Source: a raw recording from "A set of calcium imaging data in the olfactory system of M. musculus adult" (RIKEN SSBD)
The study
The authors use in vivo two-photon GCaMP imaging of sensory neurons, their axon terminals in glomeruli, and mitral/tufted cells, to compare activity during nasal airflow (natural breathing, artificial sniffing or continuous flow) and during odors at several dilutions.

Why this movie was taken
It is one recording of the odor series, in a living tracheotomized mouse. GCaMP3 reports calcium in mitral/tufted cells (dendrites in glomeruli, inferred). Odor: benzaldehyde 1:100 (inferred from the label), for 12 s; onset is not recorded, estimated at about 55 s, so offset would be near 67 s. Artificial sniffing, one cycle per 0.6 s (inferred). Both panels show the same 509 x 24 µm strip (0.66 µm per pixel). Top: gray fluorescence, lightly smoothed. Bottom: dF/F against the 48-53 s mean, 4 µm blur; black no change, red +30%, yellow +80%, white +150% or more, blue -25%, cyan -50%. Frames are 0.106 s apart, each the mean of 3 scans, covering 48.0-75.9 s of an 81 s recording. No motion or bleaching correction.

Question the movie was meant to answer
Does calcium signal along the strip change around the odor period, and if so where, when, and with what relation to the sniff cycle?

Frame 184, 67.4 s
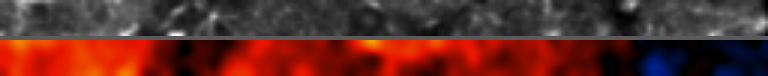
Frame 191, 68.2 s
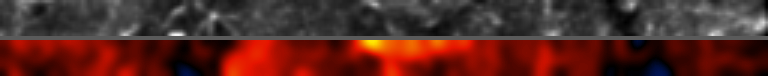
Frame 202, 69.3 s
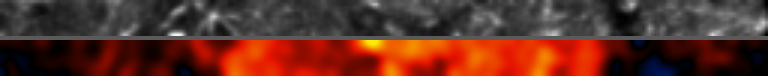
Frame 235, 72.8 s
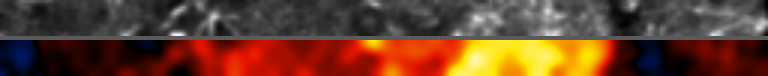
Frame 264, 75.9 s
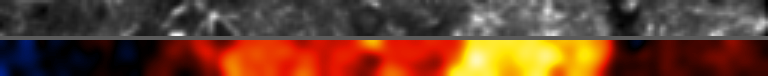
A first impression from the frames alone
After odor offset, leading-zone dendrites pulse again about half a cycle later than during odor, while another region keeps the original sniff phase. Seen in this movie and recorded in the notes: after the twentieth odor pulse, leading-zone calcium falls to about 7% (67.8 s), then returns in growing 0.6 s pulses whose crests fall about 0.26 s later in the cycle than before. The far end keeps its clean-air phase, so a clock slip or change of sniff rate cannot explain the shift. The summary records the same shift in three other trials. Established: weaker odor input generally evokes later responses within a sniff. Inference: each clean-air sniff may flush the epithelium, with benzaldehyde desorbing from mucus between sniffs, so drive would peak when flow is lowest. Odorant returning on reverse flow, or cells firing in gaps left by rhythmic inhibition, are alternatives.

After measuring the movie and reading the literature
Glomerulus pulses again, off-beat, after odor ends
In one strip of mouse olfactory bulb, in four of four repeat trials, a patch of dendrites pulsed with each artificial sniff during a strong odor, went almost quiet when the odor ended, then pulsed again for about seven seconds nearly half a sniff later, while a distant patch was back at its clean-air timing; why is untested.

No airflow, odor or sensory-terminal trace comes with these recordings, so the cause of what follows is untested. The timing itself is clear.

A mouse given artificial sniffs every 0.6 s (inferred) smelled benzaldehyde for about twelve seconds. One zone of dendrites, inferred to be mitral/tufted and about 90 µm wide as measured here, gave about twenty pulses, one per sniff. When the odor ended its calcium fell almost to baseline (0.13-0.22 dF/F, from peaks above 5), then climbed back over about five seconds to 2.4-2.8 at its highest, still pulsing once per sniff.

The rebound is off-beat. Its crests fall 0.26-0.27 s later in the cycle than the last odor pulses, in 4 of 4 trials and in 18 of 18 tiles of the zone in each. The far end, which follows clean-air sniffs before odor, acts as a clock. Against it the lead zone is about 0.07 s early during odor and 0.26 s late after. The far end is itself 0.08 s later during odor and returns afterwards, in 20 of 20 tiles per trial, assuming a constant period. Motion, saturation, repeated frames, detrending and scan averaging cannot make this relative flip. The trials are repeats of one field, so nothing is claimed about other glomeruli or animals.

Weaker drive giving later responses does not fit: as fluorescence halved during odor the crest slid about 0.05 s; at matched fluorescence in the rebound it is about 0.25 s later.

I favor, at about 45%, a sustained OFF discharge interrupted by each sniff. Early crests are near antiphase to clean-air excitation, and the pulses ride on a slow ramp. Three measurements go against it: the neighbouring glomerulus is elevated without reliable antiphase pulses in 3 of 4 trials; the pulse fraction falls as the level rises; and the crest creeps earlier, away from antiphase. The reader's desorption idea, about 22%, must explain near-silence followed by growth, which recovery of blocked sensory neurons could do. A separate late-firing cell group is also open.

The dataset record says nothing of this. The likely paper, Iwata and colleagues 2017, could not be opened and may plot the trace. The nearest opened paper, PMC13066794, reports lasting glomerular OFF responses; clean-air suppression visible only over ongoing activity is also known. What is left as new is the within-sniff flip in one zone at odor offset. Imaging sensory terminals with flow and odor traces, at other sniff periods, would decide.

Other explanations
1. Residual benzaldehyde desorbing between flushing sniffs (the reader's idea), or returning on reverse flow; about 22%. For: strong odor; pulse fraction declines with time. Against: signal nearly vanishes for about 1 s, then grows for about 5 s, which needs simultaneous recovery of sensory neurons; the odor-responsive opposite and far zones stay near baseline, though lower sensitivity could explain that. Not excluded.
2. A different late-phase cell group in the same glomerulus (e.g. mitral rather than tufted); about 17%. For: many cells are pooled. Against: uniform flip in 72 of 72 tiles, though intermingled dendrites would also look uniform. Not excluded.
3. Weak drive giving later responses, continuous with adaptation; about 7%. Against: about 0.05 s drift and a 0.25 s difference at matched fluorescence.
4. Intrinsic bursting reset at offset; about 6%. Against: period 0.5915-0.5965 s is near the sniff period and phase to the far rhythm repeats. If odor timing was sniff-triggered, this is not fully excluded.
5. Motion, focus, clock or processing artefact; under 3%.

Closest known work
Nearest: PMC13066794 (opened in passages): mouse glomerular M/T dendrites, ON and OFF responses anticorrelated, persisting for seconds, release of inhibition proposed. Same: post-odor glomerular calcium. Left as new: the within-sniff phase flip of one zone that responds both during and after odor; no sniff-phase analysis appeared in the passages read.
PMC6597857 (opened in passages): clean-air inhalation can suppress M/T cells, seen only over baseline activity. Differs: no post-odor flip found.
PMC5179112 (opened in passages): respiration-driven inhibition shifts M/T phase of optogenetic responses. Differs: not odor offset.
PMC3578271 (opened in passages): OFF responses in juxtaglomerular neurons. Differs: other cells, no sniff phase.
PMC4672005 (opened in passages): latency with concentration and adaptation. Differs: not offset.
PMC7378796 (opened in passages): GCaMP sniff-locking. Differs: no offset analysis found.
PMC3610170 (opened in passages): offset responses may reflect sniff bursts. Differs: here the sniff period is steady.

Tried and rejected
- Clock slip or rate change: rejected by simultaneous lead-far comparison and periods of 0.59-0.60 s.
- Motion: too small, no edge-dipole phase pattern.
- Fit or detrending artefact: synthetic in-phase pulses recovered unshifted.
- Zone-averaging artefact: 72 of 72 lead tiles shifted, 80 of 80 far tiles not.
- Saturation, repeated frames: negligible or none.
- Latency growth with falling drive: too small.
- Neighbour phasor test for hidden inhibition: uninformative, since loss of its clean-air pulse gives the same vector.
- Weak antiphase in the opposite zone (0.03-0.05 dF/F): possibly scattered light, not counted.
- Not available: other dilutions, sensory terminals, flow traces. Literature searches ran out.

